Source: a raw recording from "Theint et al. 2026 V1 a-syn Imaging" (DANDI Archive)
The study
Lewy body dementias involve alpha-synuclein aggregates in cortical neurons and impaired visual perception. Thy1-jRGECO1a mice were injected in primary visual cortex (V1) with alpha-synuclein pre-formed fibrils, which seed aggregates, or a control solution, then imaged awake through a cranial window over the following months.

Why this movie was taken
It is one of many recordings of spontaneous and visually evoked activity; nobody chose it for what it shows and it may be uneventful. Here the mouse is awake and head-fixed before a black screen, 4 months after injection; the file does not say which injection it got. Two-photon imaging, upper layers of V1. jRGECO1a brightens in neurons and their processes when they fire; it does not report aggregates. Left: fluorescence. Right: same field, dF/F above each pixel's 30th percentile, black 0% to white +60%; faint flickering grain is photon noise. Pixels 1.1 µm, so each panel is about 410 µm wide. An excerpt of 59.6 s, 150 frames 0.4 s apart, each averaging 4 raw frames (10 Hz), so brief events are blurred. Frames were rigidly aligned (largest shift 8 raw px); motion in depth and bleaching are uncorrected. View may be rotated or mirrored.

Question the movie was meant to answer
What spontaneous activity do V1 neurons and their processes show in this mouse at this time after injection?

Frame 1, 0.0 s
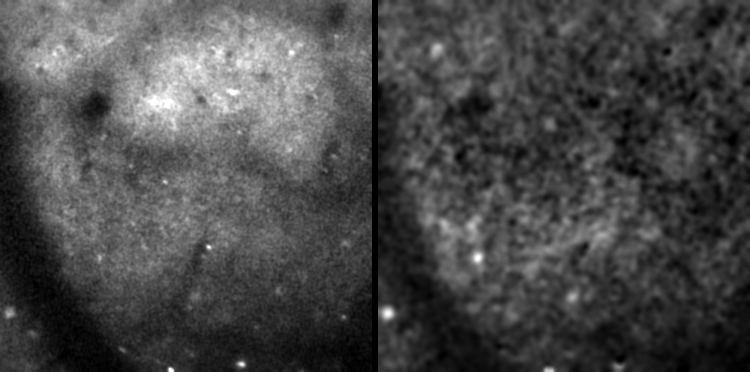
This is the upper cortex of V1 in an awake mouse, where apical dendrites of pyramidal neurons meet local and long-range axons. Calcium enters these cells when they spike, and also enters dendrites during strong synaptic input; jRGECO1a binds it and brightens, and in this transgenic family the signal halves within about 0.1–0.2 s after the last response (anesthetized V1, PMC6181368). With only a black screen, activity should come mainly from recurrent circuits, thalamic and feedback input, and arousal. The recording asks what that spontaneous activity looks like four months after injection; neither aggregates nor the injection type can be read from the image.

The plane is mostly neuropil, a felt of fine processes giving diffuse fluorescence with few recognisable cell bodies, so it probably lies in layer 1 or uppermost layer 2/3. The broad dark band curving along one edge is probably a surface vessel, whose blood carries no indicator and absorbs light. The small bright puncta could be dendrites cut across, boutons or indicator held in lysosomes, which is known in these mice (PMC6181368); brightness alone does not show firing.

At this moment the neuropil is not quiet. Its signal stands about 12–20% above baseline across the field, most strongly in the part nearer the vessel, so many fine processes probably share input already, unless the depth of focus also lifts it. One compact spot there and another across the vessel are clearly raised on top of this, consistent with calcium in single processes or small somata.

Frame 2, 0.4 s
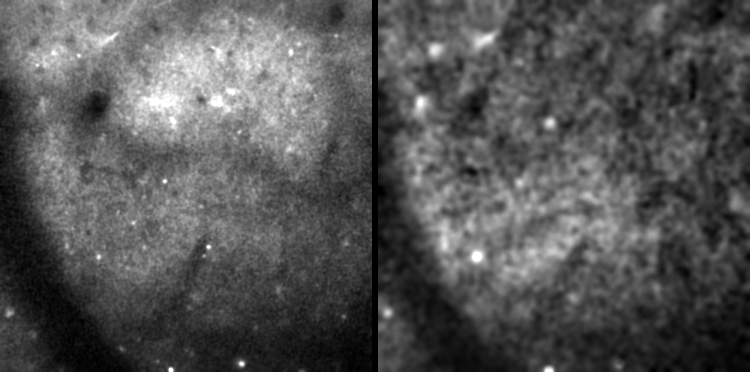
Shared activity in the neuropil strengthens while several separate processes brighten within 0.4 s. The diffuse signal reaches about 18% above baseline averaged over the field and about 30% on the side near the vessel, as near-synchronous recurrent or arousal-related input to many fine dendrites and axons could produce. The clearest single process is a short, straight, tapered segment, probably a dendrite or axon running in the plane, which stands out at the far end of the field from the spot near the vessel. That spot brightens further, and new compact spots appear beside the vessel and in the brightest neuropil. The spot across the vessel fades.

Brain movement in depth is a serious alternative. Clustered structures in the brightest neuropil also become sharper, yet they rise only to about their usual level in dF/F, so the focal plane may have shifted slightly. Simultaneous gains and losses would then be processes entering and leaving focus, and no single spot can yet be called firing. A process that brightens and decays while its neighbours stay equally sharp would favour calcium.

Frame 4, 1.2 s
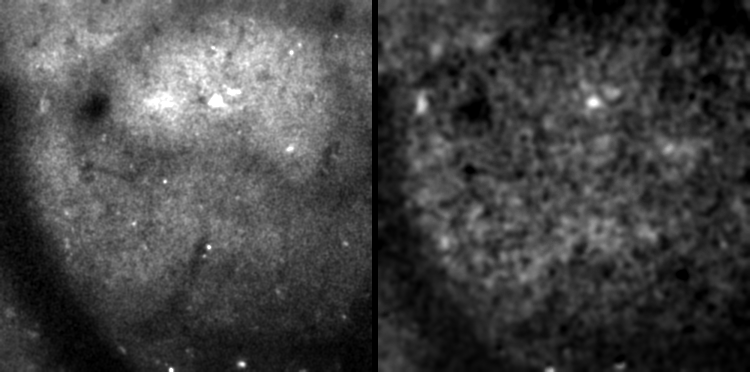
The shared activity holds at 0.8 s and begins to subside at 1.2 s: neuropil falls from about 18% to 12% above baseline, as expected if recurrent or arousal-related input eased. It is still clearly raised across the field, so this is the waning of a field-wide elevation, not a quiet state. A drop in focus could add to the fall.

Individual structures follow different time courses. The straight neurite fades over two steps, compatible with calcium being cleared after a brief event. Two neighbouring structures in the brightest neuropil, probably small somata or thick dendrites, rise together at 0.8 s; one stays high at 1.2 s while its partner declines. This cluster now exceeds its usual level, which makes activity there more plausible than at 0.4 s, but its outline also changes, so movement remains possible.

The spot near the vessel stays bright through 0.8 s, then loses most of its contrast within one step. Such an abrupt loss suits a small process leaving focus at least as well as calcium decay.

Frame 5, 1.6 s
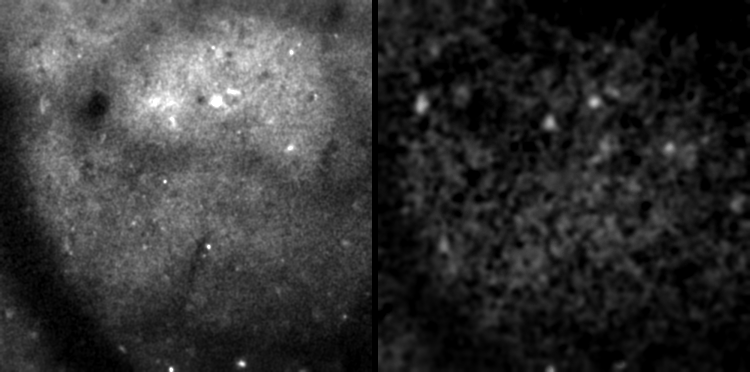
The shared neuropil signal keeps ebbing, halving again to about 6% above baseline across the field. Summed calcium in the many fine axons and dendrites has probably fallen as common input, recurrent or arousal-related, weakened. Simple blurring explains this less well than before, because puncta and small dark gaps in the brightest neuropil look sharper now, but a shift to a slightly different depth could still change the diffuse signal.

Against this falling background, a few compact structures stay raised. The brighter member of the central pair remains well above its surroundings as the neuropil dims, compatible with calcium that has not yet cleared or is renewed by more spikes. An elongated structure beside the vessel holds its level, as does a small one on the far side of the bright neuropil.

A spot just beside the cluster, up at 0.4 s and lost at 0.8 s, returns in raw fluorescence as well as dF/F. It could be a process firing again, but neighbouring structures sharpen in the same step, so it may simply have re-entered focus.

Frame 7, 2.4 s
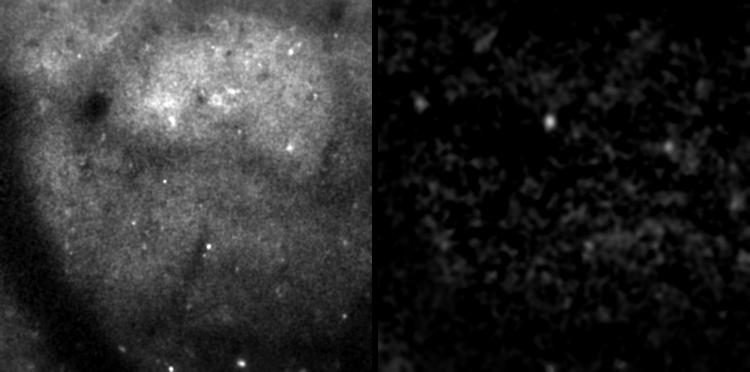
The shared signal sinks further, leaving neuropil at or near baseline almost everywhere by 2.4 s, as expected if common input stayed weak and calcium was cleared. A modest depth shift probably contributes: the dark streak through the far neuropil, likely a small vessel, becomes longer and clearer, and a faint ring-shaped profile appears beyond it.

The brighter member of the central pair drops sharply by 2.0 s and now shows a dim centre inside a brighter rim. That suggests a small soma whose nucleus holds little indicator, placing at least part of this plane in upper layer 2/3. Its loss of signal could be calcium decay, a different slice through the cell, or both.

The spot beside the cluster dips slightly at 2.0 s, then recovers while its surroundings darken. Repeated firing could sustain it, but so could a process remaining in focus. The elongated structure beside the vessel weakens, and a faint neurite appears beyond the bright neuropil. No population event occurs.

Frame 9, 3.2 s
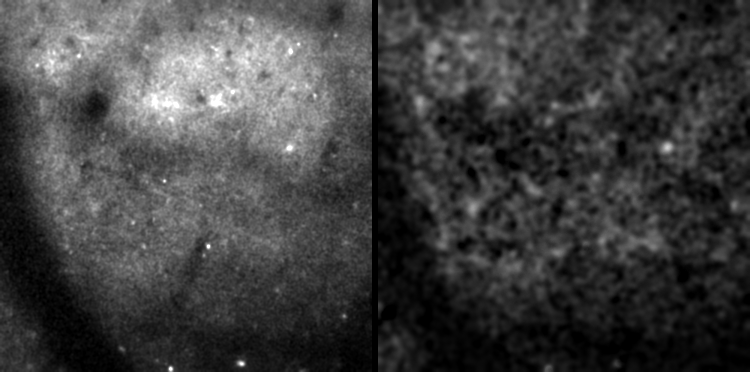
A weak rise in shared activity probably returns by 3.2 s, but the tissue also seems to move in depth. At 2.8 s only patches of neuropil lift, mainly on the far side of the bright region. One step later most of the field is modestly elevated, strongest near the small dark vessel profile. Near-synchronous input to many fine dendrites and axons, recurrent or arousal-related, could raise calcium this way.

In the same step the central pair and its neighbours sharpen, thin neurites emerge, the faint ring-shaped profile is lost and the dark streak changes shape. Refocusing could therefore supply some or most of the rise.

The spot beside the cluster dims at 2.8 s, then disappears even from raw fluorescence as other structures come into view, which favours a process leaving focus over repeated firing. The spot beyond the bright neuropil persists, and a soft one that appeared at 2.8 s on the vessel side remains; these are better candidates for local calcium, though neither is conclusive.

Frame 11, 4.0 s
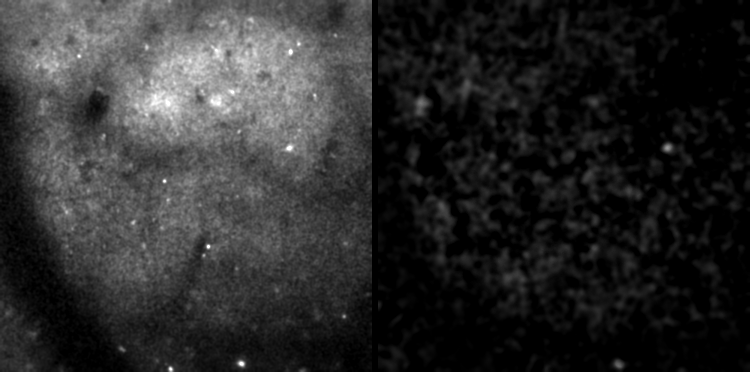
The shared neuropil signal holds through 3.6 s, spread more evenly, then collapses to near baseline almost everywhere by 4.0 s. Calcium clearing from many fine processes as common input stops could be this fast, since jRGECO1a signal in these mice halves in under 0.2 s (PMC6181368). Focus is a weaker explanation here than for the rise at 3.2 s, because puncta and vessel outlines stay about as alike between 3.6 and 4.0 s as in any quiet pair of frames, although a small shift in depth, such as the crisper edge of the small dark vessel profile suggests, cannot be excluded.

The spot beyond the bright neuropil peaks around 3.6 s and declines by 4.0 s while staying visible in raw fluorescence. It has now been raised for more than two seconds, far longer than one calcium event, so it must be repeatedly driven or simply sitting in better focus than usual. The elongated structure beside the large vessel declines as well. The central pair stays visible with only a modest excess. No single cell clearly fires in this interval.

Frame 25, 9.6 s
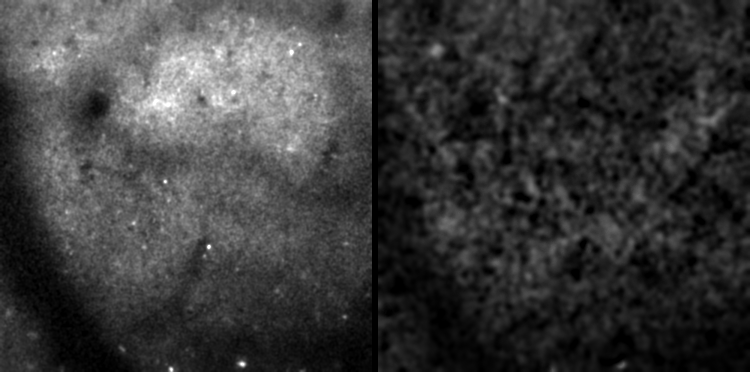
One small soma in the central pair probably fires around 4.4–4.8 s. It brightens strongly in raw fluorescence and dF/F while its partner and the nearby puncta change little, and by 6.0 s it has lost the excess but stays in view. At 5.6 s the tapered neurite first seen at 0.4 s flashes again in the same place, for a single step, with the rest of the tissue unchanged; that is the brief, local brightening expected of calcium in one dendrite or axon. Such single-process events say nothing about the population.

Shared neuropil signal is lowest at 6.4 s, then lifts modestly to about 4% above baseline at 7.6 s, with a weaker rise in the pair, and falls by 8.8 s. The same cells and puncta stay visible throughout, so a brief, weak common input, recurrent or arousal-related, is plausible here. The spot beside the cluster returns at 7.2 s and fades.

A broader rise follows at 9.6 s, to about 8% within one step. The central pair dims to faint outlines and the small vessel profile becomes rounder, so movement may contribute, but the wider view changes little. The spot beyond the bright neuropil has faded slowly over many seconds, which suits a bright structure drifting through focus better than a calcium event.

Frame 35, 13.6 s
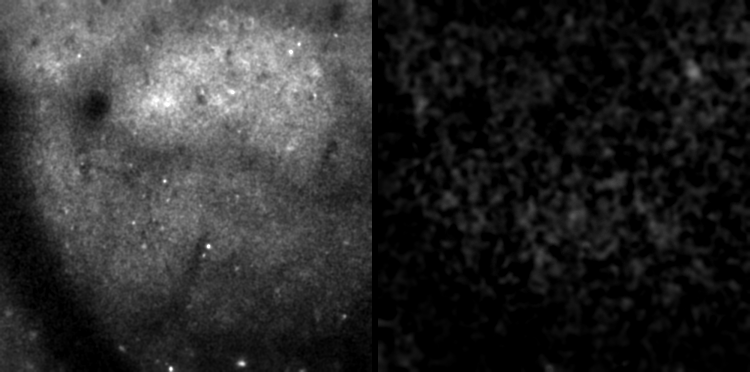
Shared neuropil activity probably surges twice, at 10.4 and 11.2 s, then ebbs over about two seconds. Each time nearly the whole neuropil reaches about 10% above baseline, with a fall to about 6% between, while the small vessel profile, which holds no indicator, stays comparatively dark. Near-synchronous recurrent or arousal-related input to many fine dendrites and axons would do this, and a fall that fast suits rapid clearance. The plane also seems to move a little, because the central pair is indistinct at 10.4 s and one member reappears at 10.8 s, so that cell's rise is not secure.

A compact structure across the large vessel is raised at 10.0–10.4 s, drops at 10.8 s and flares again at 11.2 s, in raw fluorescence too, broadly in step with the surges and perhaps driven by the same input. A thin curved neurite running beside the large vessel shows only at 12.0 s. The elongated structure beside that vessel, raised in the opening seconds, builds again from 11.6 s, peaks at 12.4–12.8 s and has lost about half its excess by 13.6 s. Nearby vessel outlines and puncta change little, so repeated local calcium is plausible there, independent of the waning neuropil signal.

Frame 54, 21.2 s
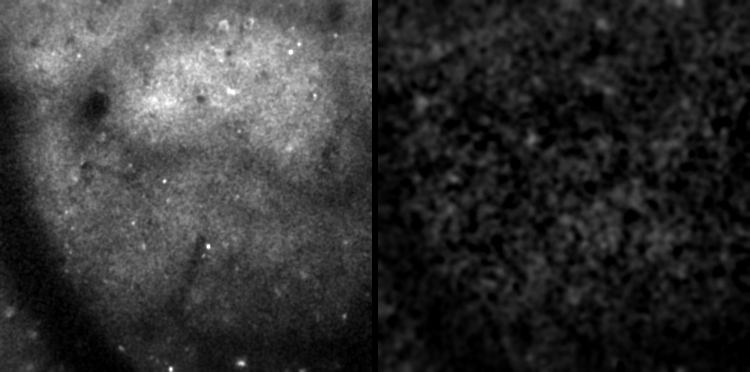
One neuron in the bright neuropil, the smaller member of the central pair, is probably active twice, and each time a thin process attached to it lights up as well, so this looks like a small soma with a dendrite. It stands out from one step to the next at 14.4 s, stays high at 14.8 s and has lost its excess by 16.0 s. It brightens again at 19.2 s, is strongest at 19.6 s, stays high through 20.4 s and is back near its surroundings at 21.2 s. Calcium entering during short bursts of spikes and then being cleared would produce this, and puncta and vessel outlines stay similar across both onsets, which favours firing over refocusing.

A second compact structure, beyond the dark streak, rises at 14.8 s and again at 19.6–20.0 s. The two may share recurrent or arousal-related input, but two coincidences are few.

The shared neuropil signal follows its own course. A weak lift accompanies the first event, but the lowest point is at 17.2 s and the largest lift, about 6% above baseline at 18.0 s, comes with no clear soma event, whereas the strongest single-cell moment falls when neuropil is low. The broad, faint lift at 21.2 s is uncertain, because ring-shaped profiles sharpen. No population burst appears.

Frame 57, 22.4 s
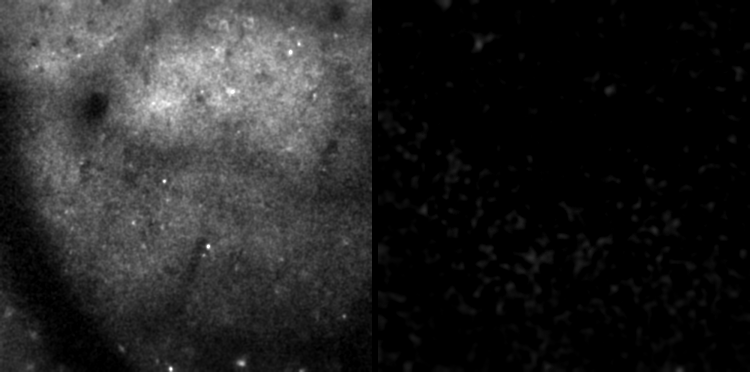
Common input to the neuropil probably stops here, and summed calcium in its fine dendrites and axons clears. The weak lift holds through 21.6 s, thins at 22.0 s and is almost gone by 22.4 s, with the last traces on the far side of the field, around the dark streak. The ring-shaped profiles and small vessel change little up to 22.0 s, so the first part of this fall looks neural. By 22.4 s the rings soften and some puncta dim, so a depth shift may add to the final drop.

Against this decline, the tapered neurite beyond the small vessel, the one active at 0.4 and 5.6 s, brightens at 21.6 s in raw fluorescence and dF/F, stays up at 22.0 s and leaves only a fragment at 22.4 s. Its return in the same place and shape, with the surrounding tissue little changed, makes repeated calcium in one dendrite or axon more likely than drift through focus, and it happens independently of the waning shared signal. A spot farther out near the field edge flares only at 22.0 s and is uncertain.

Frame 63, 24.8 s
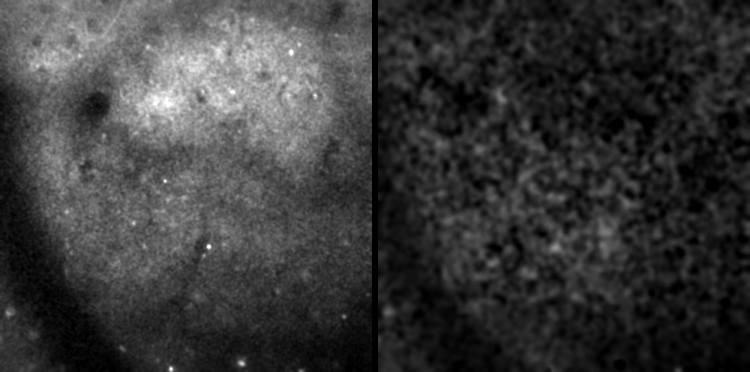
Shared activity in the neuropil probably starts to build again after about two seconds of near-quiet. A weak, patchy signal of about 2% above baseline returns by 23.2 s and stays level through 24.0 s. The rise then spreads across most of the field at 24.4 s and strengthens to about 8% at 24.8 s, mainly between the large vessel and the dark streak, while the brightest neuropil rises about half as much. Many fine axons and dendrites receiving weak common input, recurrent or arousal-related, could produce this spread-out signal without any one cell dominating.

Depth movement is again a strong alternative. As the signal climbs, the ring-shaped profiles soften, the central pair loses definition and the dark streak fades. A long thin neurite emerges near the field edge with no matching dF/F peak, so it has probably come into focus rather than fired. The raised spot beside the small vessel could come from its shifting edge. No soma clearly fires.

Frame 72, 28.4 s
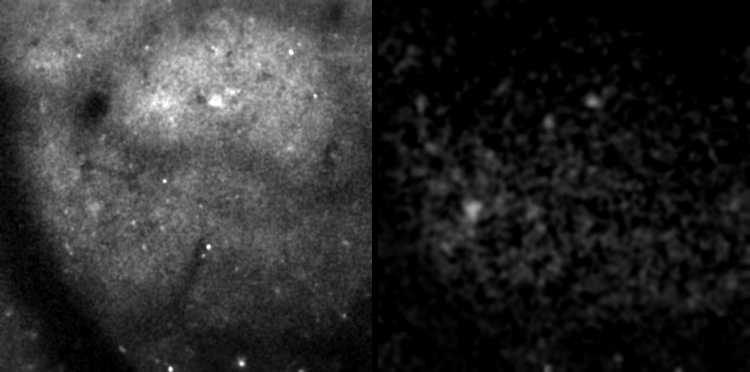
Both members of the central pair brighten in turn around a late peak of common input to the neuropil, but the brain moves strongly at the same time. The smaller member, the neuron with the thin dendrite, is raised from 26.4 s, stands out at 27.2 s in raw fluorescence and dF/F, and has lost most of its excess by 28.0 s. Its partner rises at 27.6 s, is the brighter one at 28.0 s and is fading at 28.4 s. Separate spike bursts would explain it. However, the view changes more at 26.8–28.0 s than at any earlier time, puncta smear at 27.2 s, and the spot near the vessel that vanished after 0.8 s reappears at 27.6–28.0 s and goes again, so a returning depth may have exposed each in turn.

A compact structure across the large vessel rises at 25.6 s, peaks around 26.0–26.4 s and fades, apparently independently. Shared neuropil signal persists and peaks at 27.6 s, about 10% above baseline and patchily stronger beside that vessel, then halves by 28.0 s, falling most completely in the bright neuropil. A soft, soma-sized profile between the vessels, where a soft spot appeared at 2.8 s, brightens only at 28.4 s, possibly the start of another event.

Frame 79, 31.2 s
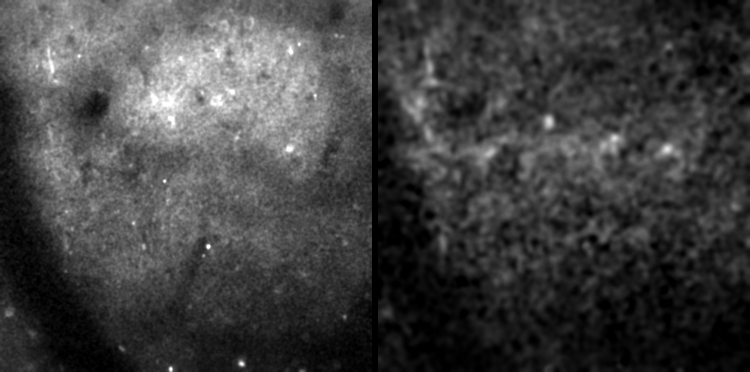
Common input to the neuropil probably stays weak until 29.6 s, then builds again, modestly at 30.4 s and across most of the field by 31.2 s. Recurrent or arousal-related drive could do this, but the last step may be partly movement, because the strongest band follows the edge of the bright neuropil, where a small displacement alone would raise dF/F. At 30.8 s the smaller member of the central pair lights up again with its thin dendrite and is back near its surroundings 0.4 s later, a brief calcium event in that neuron if focus was steady.

While the network is quiet, the compact spot beside the cluster, a small soma or thick process already seen in the first seconds, brightens to a peak near 29.2 s, is largely lost by 30.4 s and returns at 31.2 s. Its first rise against dark surroundings suits local calcium; its return could be refocusing.

The soft profile between the vessels loses nearly all its excess by 28.8 s, so any firing there was brief. A straight neurite beyond the small vessel appears sharply at 31.2 s. It lies about 60 µm from the tapered one seen at 21.6 s and is a different process; firing and entry into focus remain indistinguishable for it.

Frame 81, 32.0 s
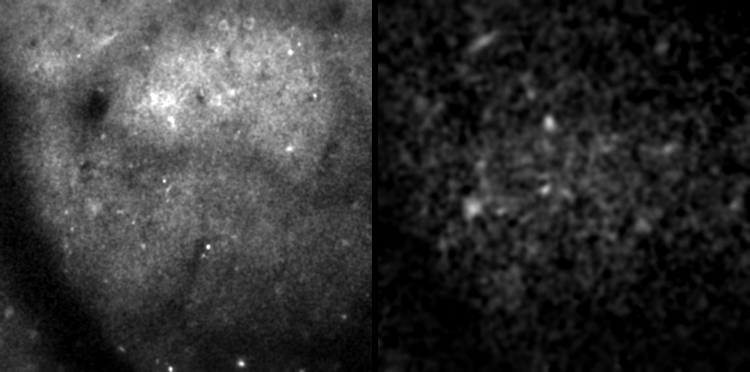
The weak common input ends and calcium in the neuropil's fine processes probably clears. The shared signal holds at 31.6 s, then roughly halves by 32.0 s to about 5% above baseline. The band along the edge of the bright neuropil breaks up too, which fits displacement, but puncta and vessel outlines otherwise stay alike, so calcium clearance explains the fall at least as well as depth movement.

A soma-sized structure between the vessels, where soft signals appeared at 2.8 and 28.4 s, brightens at 31.6 s and remains clear in raw fluorescence and dF/F at 32.0 s while its surroundings darken. A faint elongated signal leading toward it fades first. This could be one neuron and its dendrite firing, with calcium lasting longer in the thicker part, but their connection is not certain.

The straight neurite seen at 31.2 s vanishes just as the tapered neurite active at 21.6 s lights up again, then dims. The swap could be refocusing, yet the tapered process has now come on four times in the same place, so independent brief calcium events are at least as likely. The compact spot in the bright neuropil stays raised throughout, so repeated calcium remains possible there.

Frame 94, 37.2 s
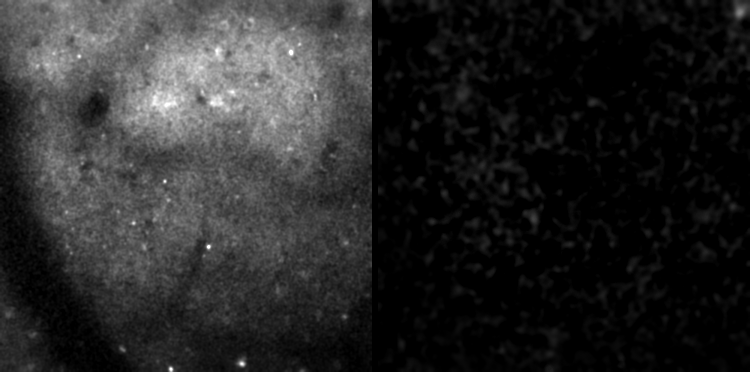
Single-cell events continue through several seconds of weak common input to the neuropil, which then stops almost completely. The soma-sized structure between the vessels has lost its signal by 32.4 s, so its calcium was brief. The compact spot in the bright neuropil stays raised at 32.8 s and is mostly gone by 33.6 s; the larger member of the central pair, bright at 32.8 s, fades too. The smaller member then fires: it rises at 34.8 s, stands out with its thin dendrite at 35.2 s and is fading at 35.6 s. The tapered neurite beyond the small vessel flashes at 36.0 s, again for a single step.

Diffuse signal is weak but widespread at 33.6–36.4 s, about 4–7% above baseline and shifting in patches, as scattered recurrent or arousal-related input might produce. The compact structure across the large vessel peaks at 34.0 s, is lost at 34.8–35.2 s and peaks again at 36.0 s, in raw fluorescence too. This fits repeated firing of one cell or process, though local refocusing remains possible.

By 37.2 s neuropil is among its quietest so far, apart from one spot at the field edge. Puncta and vessels look alike before and after this fall, so input has probably eased and calcium cleared.

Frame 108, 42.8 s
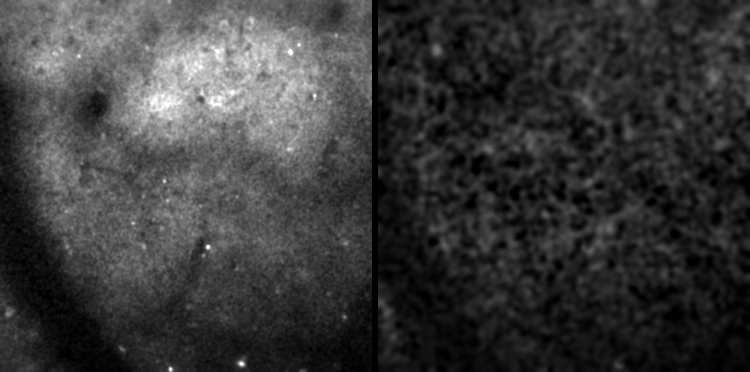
Common input to the neuropil probably stays weak and intermittent, and one soma stands out against it. The quiet lasts through 38.0 s. A lift of about 3% at 38.8–39.6 s favours the bright neuropil and the tissue beyond it and is nearly gone by 40.0 s. A faint, even rise follows at 40.8 s, the signal almost disappears at 41.6 s, and a patchier rise at 42.0 s with a small focus beside the dark streak grows until most of the field is modestly raised at 42.8 s. Weak recurrent or arousal-related drive to many fine processes could cause this.

At 39.6 s one of the two ring-shaped profiles at the far margin of the bright neuropil brightens sharply, then loses most of the excess at 40.0 s. Its ring is probably cytoplasm around a nucleus with little indicator, and the neighbouring ring stays the same, so this is a good candidate for a brief burst of spikes in one neuron.

The compact structure across the large vessel is weakly raised from 40.0 to 42.0 s, largely independently of the neuropil. Repeated firing or slow drift through focus could sustain it. The larger member of the central pair stays visible as a ring with little excess calcium, with a faint process beside it at 42.8 s.

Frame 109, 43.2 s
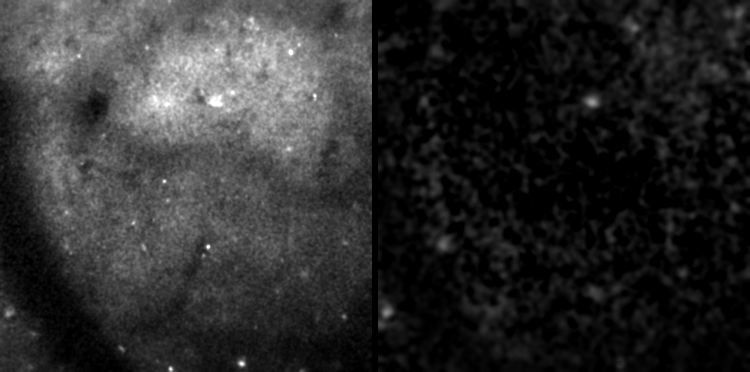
One small soma, the larger member of the central pair, probably becomes active just as common input to the neuropil eases. It turns into a compact bright body in raw fluorescence and the strongest dF/F focus in the field, about 30% above its surroundings, while the neuropil falls from about 8% to 3% above baseline. Local calcium would do this, because a field-wide change in brightness could not lift one cell as its surroundings fall.

Movement in depth is a weaker explanation here than for the paired events at 27–28 s. The ring-shaped profiles near the margin of the bright neuropil remain visible, and the puncta and vessels match the previous frame as well as usual, so a bright body has probably not just drifted into the plane. The cell was already outlined as a ring 0.4 s earlier, which fits cytoplasm filling with calcium-bound indicator. Decay of this signal with the focus steady would favour firing further.

Compact structures on both sides of the large vessel also rise, weak evidence of shared firing. Residual neuropil signal is patchy, with no population burst.

